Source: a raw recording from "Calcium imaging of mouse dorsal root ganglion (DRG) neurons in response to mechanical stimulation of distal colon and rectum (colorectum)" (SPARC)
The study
Colorectum, spinal nerves and T12 to S1 DRGs are removed still connected and kept in 32–34°C Krebs solution. The colorectum is distended (15 and 60 mmHg), sheared by flow (20-30 ml/min), then given chemicals (acidic hypertonic solution, inflammatory soup), to characterise afferent chemosensitivity and locate the neurons.

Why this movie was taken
It is one of many recordings, not chosen for its content. It shows the L1 DRG of mouse 20180525 (male, 20.1 weeks, saline group); the file name indicates mucosal shear. VGLUT2 sensory neurons express GCaMP6f (brighter when calcium rises); only a small share of a ganglion's neurons serve the colon. Top: widefield fluorescence, reduced in size. Bottom: same field, aligned, each spot's rise over baseline relative to its surroundings (black none, white 4%), lightly smoothed in space and time. It hides field-wide changes; focus shifts, movement or debris can light it up, and rings or crescents are probably dust. 174 frames, 0 to 32.9 s, one kept in 19, so brief events can be missed. Stimulus onset and scale are not recorded.

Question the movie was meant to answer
Do any neurons in this ganglion change their calcium signal during colorectal mucosal shear, and if so, where and when?

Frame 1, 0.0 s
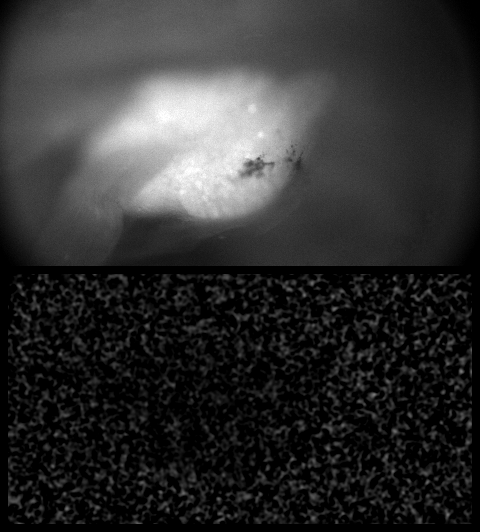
The L1 dorsal root ganglion is at rest here, or at least no neuron stands out as active. It houses the cell bodies of pseudounipolar sensory neurons, each sending one axon branch to the periphery and another toward the spinal cord. A small minority reach the colorectum, at this level mainly through the lumbar splanchnic nerves. Flow across the mucosa should deform their endings and open mechanically gated channels. If spikes result and invade the soma, voltage-gated calcium channels open and GCaMP6f brightens within a fraction of a second, then decays over roughly a second. The soma therefore reports what a distant ending felt, though a few spikes may be too little to detect.

VGLUT2 neurons pack the ganglion's lower lobe as a mosaic of rounded somata, while the upper part is blurred, probably because it lies out of focus or under sheath and root. A few somata glow more strongly, which may reflect more indicator or higher resting calcium; baseline brightness alone is not firing. The dark branched patches are probably melanocytes in the capsule, masking cells beneath. The rise map holds only fine noise, weakest over the bright ganglion, where more photons make the signal steadier, with no soma-sized spot. Whether flow has started is unknown.

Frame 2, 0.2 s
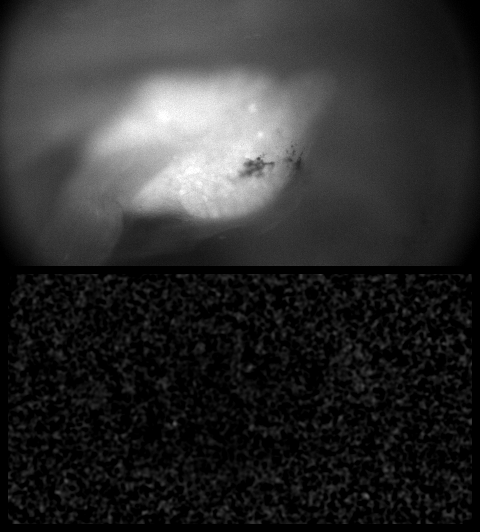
The ganglion's neurons stay quiet over this first fifth of a second, with no soma showing a calcium rise that clearly exceeds the background flicker. Two faint specks appear over the ganglion, one beside a bright soma in its upper part and one at the upper margin of the lower lobe. Both are close to the noise and seen only once, so I would not call either a response. If a neuron there had begun to fire, GCaMP6f should keep that same soma bright over the next few frames, because the indicator decays more slowly than this frame interval.

The general dimming of the rise map extends beyond the ganglion, so it probably reflects smoothing over more frames rather than falling calcium. The silence cannot yet be read as insensitivity to shear: flow may not have started, or the few colonic afferents here may be firing too little to detect.

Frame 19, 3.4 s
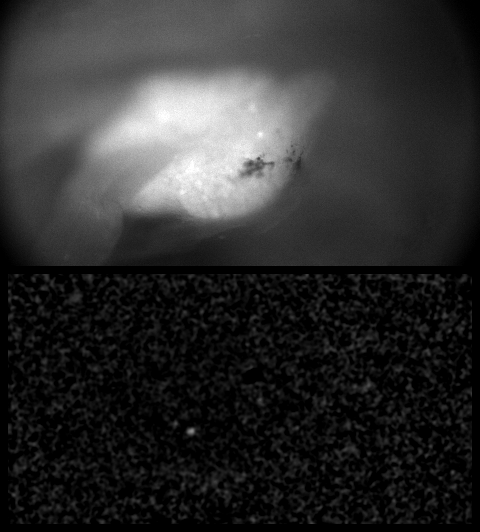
One neuron in the lower lobe probably begins to respond at the end of this interval. A compact, soma-sized rise stands clearly above the noise among the packed cell bodies to the left of the melanocytes, and it was absent half a second earlier. That fast onset fits a burst of spikes invading the soma and opening its calcium channels. It is clear in only one frame so far, so persistence must confirm it, and without a stimulus mark it cannot be assigned to shear rather than spontaneous firing.

The small cell at the lobe's upper margin proves more than a single flicker: it stays weakly raised at one site until about 2.4 s, sinks, and is faintly back beside the new spot. It may be weakly active or a bright edge that moves slightly.

The bright soma in the upper part dims from about 1.3 s and leaves a dark gap in the rise map, so its calcium may be falling from a raised start. The small bright cell above the melanocytes does the opposite, creeping up from about 1 s and just emerging from the noise by 3.4 s. Most other neurons stay quiet.

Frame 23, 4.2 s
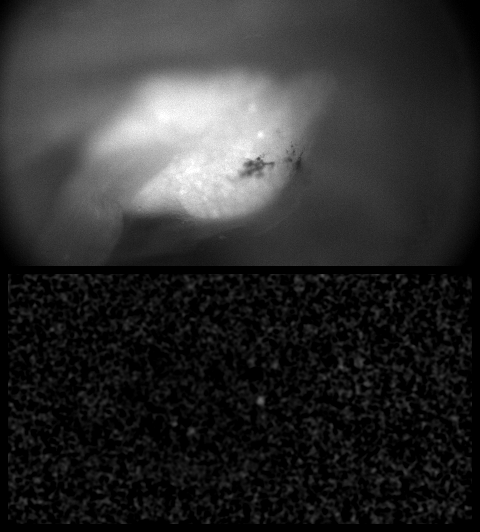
The lower-lobe neuron fired a brief burst and is recovering. Its rise stays confined to the same soma, is strongest near 3.6 s and has fallen to a little under half of that peak by 4.2 s. This pace matches the decay of about 0.7 s reported for single spikes in sensory neurons imaged with the slower variant GCaMP6s (PMC5898788), so it fits one or a few spikes followed by calcium clearance rather than sustained firing. Mucosal colorectal afferents are generally silent at rest and answer light stroking with a brief burst (PMC6288476), which this resembles, but resemblance does not identify the cell or its stimulus.

Meanwhile a second soma brightens: the small, already bright cell just above the melanocytes. It emerges from the noise at almost the same moment as the burst, near 3.2 to 3.4 s, and keeps building to a clear spot at 4.2 s as the first fades. A shared drive is therefore possible, but this cell has been climbing smoothly since about 1 s with no step at the burst, so a shared volley is not shown. The slow climb could mean calcium accumulating over repeated spikes, or some non-spiking change. The upper soma remains dimmed.

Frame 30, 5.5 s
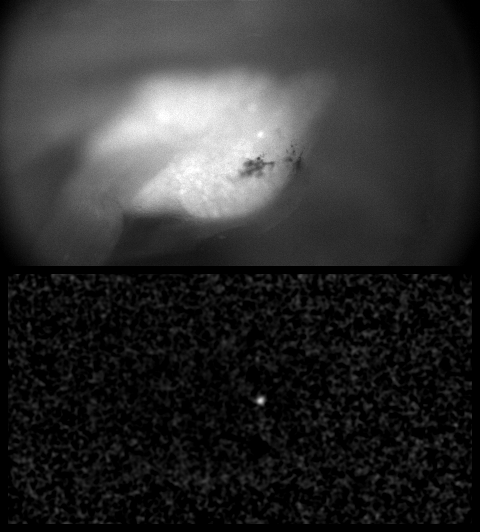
The bright neuron just above the melanocytes keeps gaining signal, perhaps through sustained or repeated firing. It pauses briefly between 4.2 and 4.6 s, by no more than the flicker, then climbs steadily to its strongest so far at 5.5 s, approaching the map's 4% ceiling. Since GCaMP6f would decay substantially within a second after a single burst, a rise lasting this long needs continuing calcium entry, as when spikes arrive faster than pumps and buffers clear their calcium. No separate spikes or bursts can be resolved within it.

A simple focus change does not explain the rise well: the soma brightens without becoming narrower, and the pigment edges and packed somata nearby stay equally sharp. The upper soma reaches its dimmest near 5.3 s, about 30% less bright above its surroundings than at the start, and is hardly any wider, so plain blurring does not account for that fall either. A real calcium change in each cell, or some local movement under overlying tissue, remains possible.

The lower-lobe neuron sinks to background by 5.5 s after a low tail, which supports a brief burst. No other soma joins convincingly.

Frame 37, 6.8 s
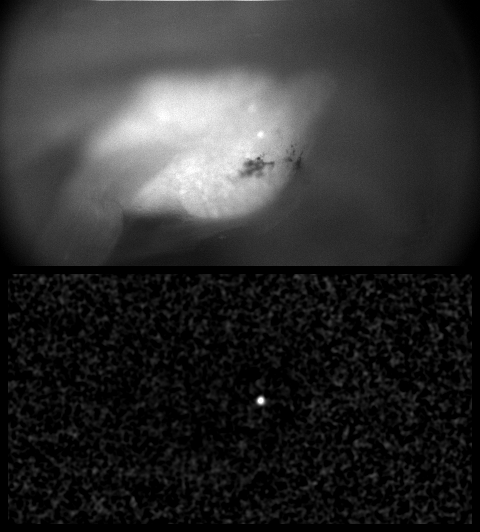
The neuron just above the melanocytes keeps gaining signal, so if this is calcium, entry still outpaces removal by pumps and mitochondria. Its soma brightens almost without interruption from 5.5 s, and its centre reaches the map's 4% ceiling before 6.8 s, which hides any further rise there. Steady firing would normally bring GCaMP6f to a plateau within a second or two. A climb lasting this long therefore suggests an accelerating train or slow build-up of calcium in the soma, perhaps because its ending is under maintained drive and adapts slowly. It is no ordinary spike response, however: in a comparable ganglion preparation transients were recognised by a 3% rise within 200 ms (PMC6513768), and this soma gains only about 0.3% in that time.

The rise stays confined to this one cell, which does not sharpen as it brightens, while nearby somata and the melanocyte edges show no matching change. That argues against tilt or focus drift as the whole cause. The upper soma stops fading and begins to recover, so the two cells now rise together rather than in opposition. The lower-lobe neuron remains silent, and no other neuron is clearly recruited.

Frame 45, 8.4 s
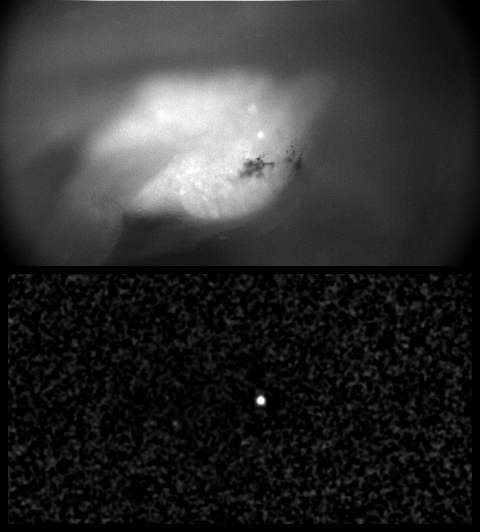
The neuron just above the melanocytes holds its raised signal throughout this interval, so it has probably settled into maintained firing, with calcium entry roughly balancing or still slightly exceeding removal. Its centre stays at the map's ceiling while the saturated core widens a little, and the soma itself gains slightly, so the climb is levelling off. Neither a sharp decay nor a new step appears, as would be expected if the firing had stopped or a strong fresh burst had arrived.

The upper soma recovers much of the brightness it had lost, without narrowing, while the packed lower-lobe cells look no sharper than before. Both bright cells therefore rise together here, which tells against a tilt that brings one into focus as the other leaves it, and favours separate calcium changes, though it does not prove them.

The small cell at the lower lobe's upper margin brightens weakly again from about 8.0 s, no more strongly than in the first seconds. The neuron that burst earlier stays silent, and no other is clearly recruited.

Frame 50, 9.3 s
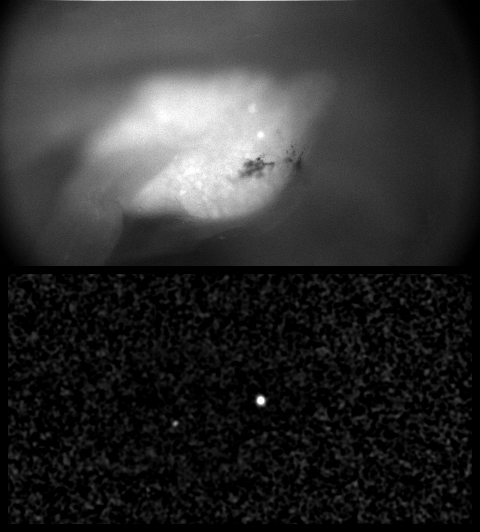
A second cell is probably joining in, the small one at the upper margin of the lower lobe. Its signal roughly doubles from 8.4 s, strengthening from about 8.7 s into a compact spot that holds its place to 9.3 s. This gradual rise fits low-rate firing whose calcium sums between spikes, and it is slower than the abrupt burst of the earlier lower-lobe neuron. The spot is still weak and smaller than the main one and lies at a bright edge, so slight tissue movement could also produce it.

The neuron above the melanocytes keeps its raised calcium signal at the map's ceiling, with no sign of decay. Meanwhile the upper soma regains the brightness it had at the start and its dark gap fills in, so whatever dimmed that cell is reversing without the active neuron falling. Two cells brightening side by side do not behave as opposite ends of a tilting field. The cell that burst near 3.6 s remains silent.

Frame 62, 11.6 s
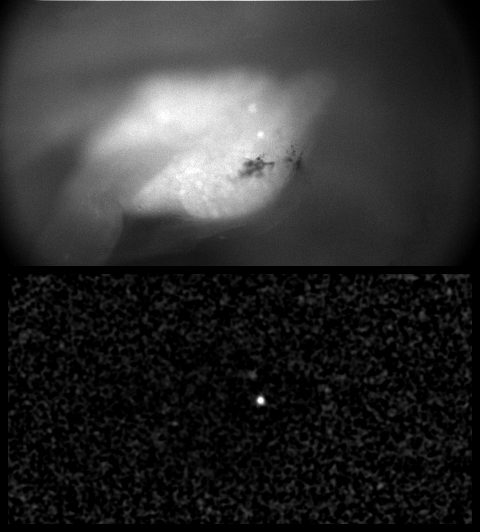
The neuron above the melanocytes is probably starting to slow its firing: its signal stays high, but the saturated core shrinks gradually between about 10 and 11.6 s, and the soma has lost more than a tenth of its brightness above its surroundings. GCaMP6f would fall much faster if spikes had stopped, so calcium is probably still entering at a reduced rate, as in slow adaptation of an ending or its spike generator.

The small cell at the lower lobe's upper margin brightens further to a peak near 10.1 s, then fades to a weak remnant by 11.6 s, about the level it had in the first seconds. A rise and fall over roughly three seconds fits a short period of low-rate firing, though its bright edge still allows a movement artefact.

The upper soma now rises above its own baseline, faintly from about 10 s and most clearly at 11.6 s. This continues the steady recovery that began while the main neuron was still climbing, so it is not simply the mirror of that neuron's decline. It may be weakly active; both cells change brightness without the change in apparent size that refocusing should bring.

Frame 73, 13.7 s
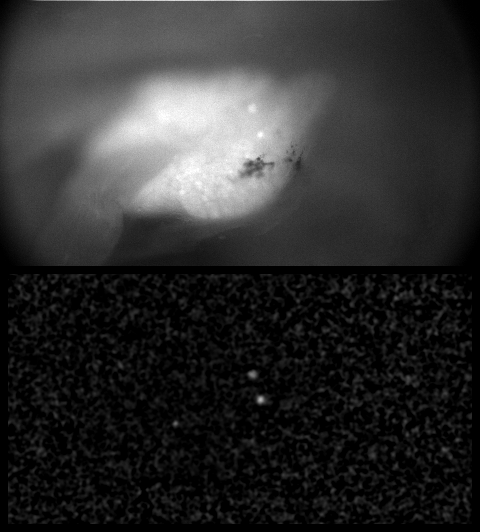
The neuron above the melanocytes is losing calcium signal in earnest: it eases until about 12.9 s, then drops clearly below the map's ceiling by 13.7 s, while staying well above baseline. If this is calcium, firing has slowed enough for pumps and buffers to outpace entry. The fall is gentler than I would expect of GCaMP6f after an abrupt stop, so some spiking probably continues.

Its upper neighbour keeps growing, from a faint smudge into a compact, soma-sized rise by 13.7 s. That neuron could be starting slow, summing activity. The two cells move in opposition here, as they did in the first seconds, but they rose together from about 5.5 to 9.3 s, and neither changes width as refocusing would require. Two cells active on overlapping schedules therefore fits better than one tilting field, although a local movement affecting each differently is not excluded.

The small cell at the lower lobe's upper margin never quite goes quiet and strengthens a little from about 12.4 to 13.7 s, perhaps a second spell of low-rate firing or the same edge moving. The early-bursting neuron stays silent.

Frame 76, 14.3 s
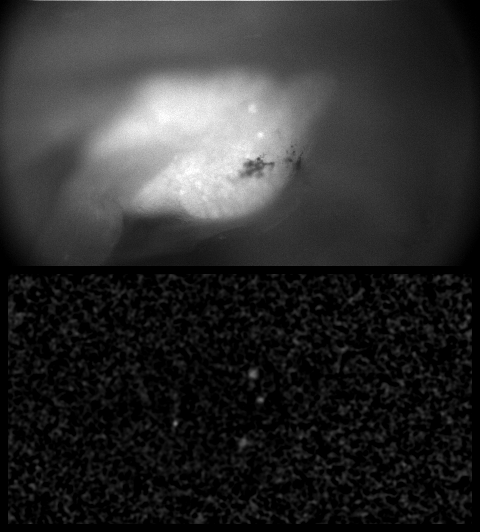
The neuron above the melanocytes now loses calcium signal faster, falling by roughly half in 0.6 s while remaining above baseline. That pace suits GCaMP6f decay once spikes become sparse or stop, so firing has probably dropped sharply after its slow decline. Its upper neighbour holds a nearly steady rise instead of climbing further. The pair therefore no longer trade signal, which mildly weakens simple tilt as the full explanation, although that neighbour's plateau could equally be weak firing or a settled focus.

A new faint patch appears at the lower edge of the pigmented melanocyte cluster, diffuse at first and more compact by 14.3 s. A neuron partly hidden by pigment could be starting to fire, but a small tissue shift that uncovers brighter cells beside the pigment is at least as likely. The small cell at the lower lobe's upper margin stays weakly raised, with a faint streak beside it, which also hints at movement.

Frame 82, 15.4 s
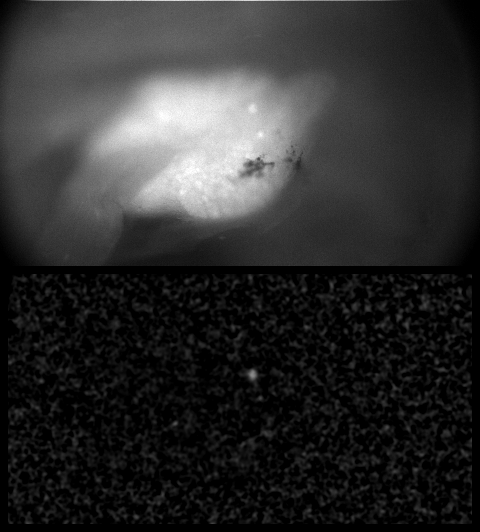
The neuron just above the melanocytes is almost back to its starting calcium signal, ending a rise of about 12 s. Its spot fades unevenly, with a small rebound near 15.0 s that barely exceeds the flicker, and only a trace remains at 15.4 s. If this is calcium, spiking has become sparse or stopped and pumps have cleared most of the load; a brief late spike or two cannot be ruled out.

Its upper neighbour strengthens from about 14.8 s, as this cell fades further. Recruitment of a second, slowly firing neuron could explain this. The opposite pairing alone would also suit continued tilt, but neither soma changes its apparent size as it brightens or fades, so tilt is the weaker reading; the return to baseline does not by itself settle the first cell's case.

The patch by the pigment stretches into a faint streak and dissolves, which favours tissue shift at the melanocyte edge over a firing soma. The small cell at the lower lobe's upper margin also weakens.

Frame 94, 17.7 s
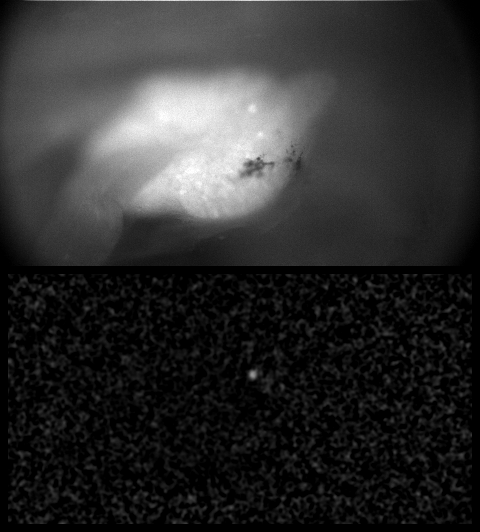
The bright upper soma keeps a raised signal throughout this interval, reaching its highest so far near 16.0 s, dipping slightly around 16.5 to 16.9 s and recovering by 17.7 s without reaching the map's ceiling. GCaMP6f should fade well within 2.3 s after a single burst, so if this is calcium, the neuron probably fires at a low, fairly even rate, with entry matching clearance. Better focus alone would have made this soma clearly narrower than when it was dim, which it is not, though the faint haze beside it at 17.7 s suggests that some movement continues.

The neuron just above the melanocytes loses its last trace and reaches baseline, so its long episode is over and no late train follows. The upper neighbour no longer changes in opposition to it.

The small cell at the lower lobe's upper margin briefly brightens again at 15.8 s and is lost by about 17 s. That fits a few intermittent spikes, though edge movement remains possible. The early-bursting neuron stays silent.

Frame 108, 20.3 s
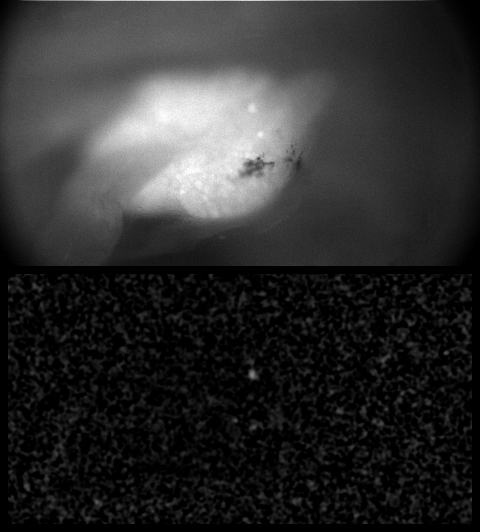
The bright upper soma still holds its raised signal, now more than six seconds after it became compact, and it is only slightly weaker at 20.3 s than at 17.7 s. If this is calcium, spikes must keep arriving, since GCaMP6f would have faded within a second or two of the last one; the slight sag could be slow adaptation, but it is hardly larger than the flicker. The neuron just above the melanocytes stays at baseline apart from a weak bump near 19.2 to 19.8 s, barely above noise, so the upper soma's steadiness no longer mirrors any change in its neighbour.

The small cell at the lower lobe's upper margin is silent from about 18.5 s. A different speck appears for under half a second around 20.0 s, right beside the pigment, and at 20.3 s a faint patch lies over the melanocyte cluster, where pigment masks the neurons. Together these point to a small tissue shift uncovering brighter cells rather than to firing. The early-bursting neuron stays silent.

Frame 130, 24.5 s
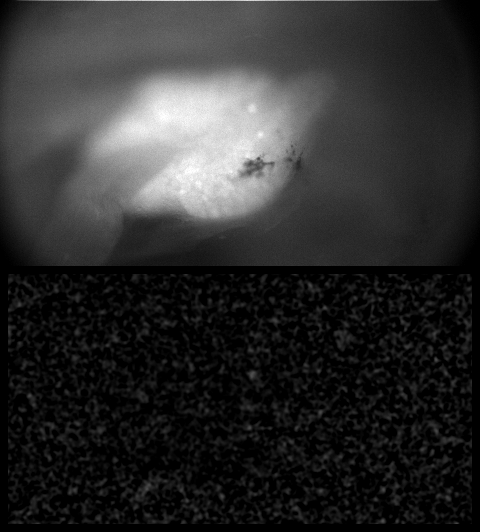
The bright upper soma loses about half of its signal, which, if calcium, means its spiking has slowed and pumps are gaining on entry. It holds its rise through 21.9 s, weakens slightly by 22.4 s, then drops to roughly half its plateau by 23.2 s. It stays there, clearly above noise, to 24.5 s. An abrupt stop would have let GCaMP6f fade almost completely in that time, so this looks more like a step down in firing rate than its end.

The neuron just above the melanocytes is weakly raised for most of 20.5 to 23.4 s, at about a quarter of the map's range, and returns to baseline by 23.8 s. This second, low episode lasts too long to dismiss as a flicker. It could be a short spell of sparse firing, but it overlaps a slight displacement of the tissue and flecks along the pigment, so movement could contribute. It begins while the upper soma is still high, so the two do not simply trade signal. The small cell at the lower lobe's upper margin and the early-bursting neuron stay silent, and no new neuron is convincingly recruited.

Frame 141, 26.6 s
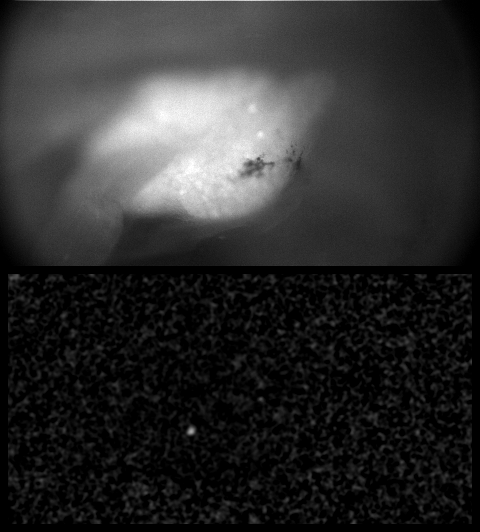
A neuron in the upper part of the lower lobe, left of the melanocytes, probably fires a burst at the end of this interval. Its soma stays at background through 26.2 s, then stands out at 26.6 s as a compact rise of about 4%, well above the flicker. An onset within about 0.4 s fits one or several spikes opening somatic calcium channels. Cells nearby show no matching rise or streak, so tissue shift is a weaker explanation, but one clear frame cannot show persistence. The rise sits exactly where the early-bursting neuron lay, so this is most probably the same soma firing again, about 23 s after its first burst.

The bright upper soma sinks further and flickers near noise, with a faint return at 26.2 s, so its long episode is ending gradually rather than abruptly. The neuron just above the melanocytes shows only faint bumps near 25.3 and 26.6 s, too weak to call firing. Without a stimulus mark, the new burst could be shear-evoked or spontaneous.

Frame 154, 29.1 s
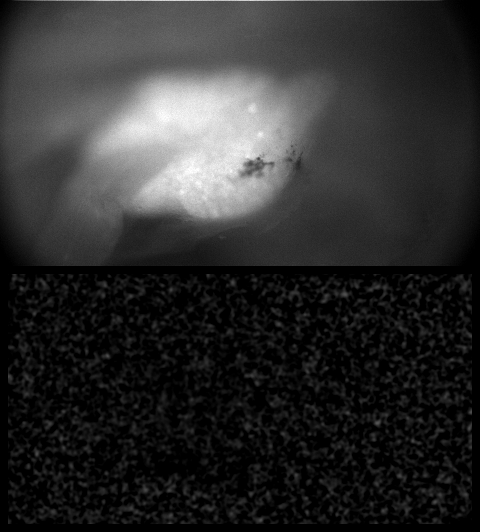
The neuron in the upper part of the lower lobe bursts again and then recovers, which confirms the event at 26.6 s as a real transient. Its soma peaks near 26.8 s, falls to about half by 27.2 s, jumps again between 27.4 and 27.8 s to its brightest, drops by more than half by 28.3 s, and nears the noise by 29.1 s. Two abrupt rises about 1 s apart, each followed by decay over less than a second, fit separate spikes or groups of spikes followed by calcium clearance. The second jump is no larger than the first in the soma's own fluorescence, so its higher peak needs no stronger burst: it starts from calcium left over by the first.

Both rises stay confined to one soma, at the same place as the burst near 3.6 s, while neighbours and melanocyte edges hold steady, so this is stronger evidence of firing than the slow ramps seen earlier. Repeated bursts could reflect intermittent deformation of its ending by flow, or intrinsic firing. The neuron just above the melanocytes and the bright upper soma show at most weak fluctuations, so its bursts are not part of a shared volley.

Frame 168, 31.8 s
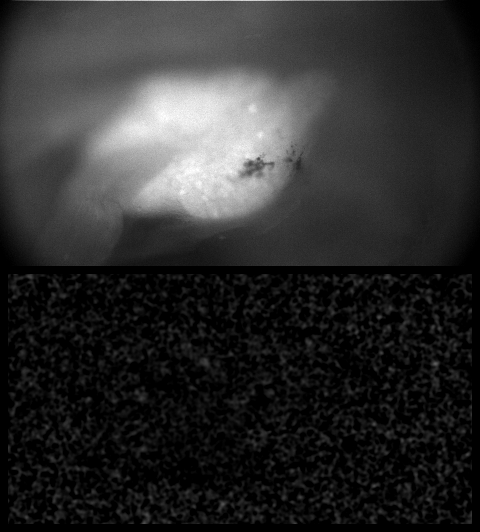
The ganglion's neurons are quiet again, with no soma rising convincingly above the flicker. The neuron that burst at 26.6 and 27.8 s stays at background throughout, so its calcium has been cleared and no third burst of detectable size follows within about three seconds of its recovery. Its two bursts therefore look like a short cluster rather than the start of sustained firing. That could mean its drive was brief or that its ending adapted, but without a stimulus mark it could equally be intermittent spontaneous activity.

The neuron just above the melanocytes and the bright upper soma also remain near baseline, so neither long episode has resumed. Weak hazes within the ganglion around 30.8 to 31.8 s are diffuse and comparable to noise, so I would not count them as recruitment. Low-rate firing below detection remains possible, and this quiet does not show whether flow is on or off.

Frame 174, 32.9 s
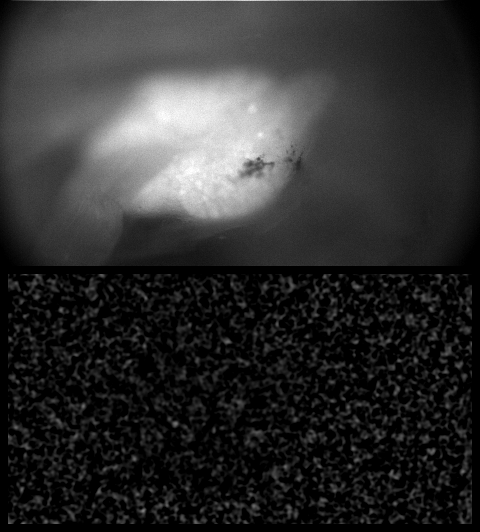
The ganglion's neurons end the recording much as they began, with no soma showing a convincing calcium rise. The neuron that burst twice near 27 s, the one just above the melanocytes and the bright upper soma all stay near baseline, so none resumes detectable firing. A faint speck at the lower lobe's upper margin at 32.7 and 32.9 s may be the intermittent small cell again, since it falls on the same site, but it stands only a little above the noise. Weak haze over the melanocytes near 32 s is more likely slight tissue movement, and the coarser flicker in the last frame extends beyond the ganglion, as expected when temporal smoothing has fewer frames.

Over the whole movie, the best evidence for firing is the brief, abrupt transients in the lower lobe near 3.6, 26.8 and 27.8 s, which come from the same place and so probably from one neuron. The long changes in the two bright cells are not well explained by focus, because the somata brightened and dimmed without the change of width that blurring brings; sustained or slow calcium changes are likelier, but too gradual to show spikes. Few cells changed, which fits sparse colonic innervation, but without stimulus timing none can be called shear-evoked.

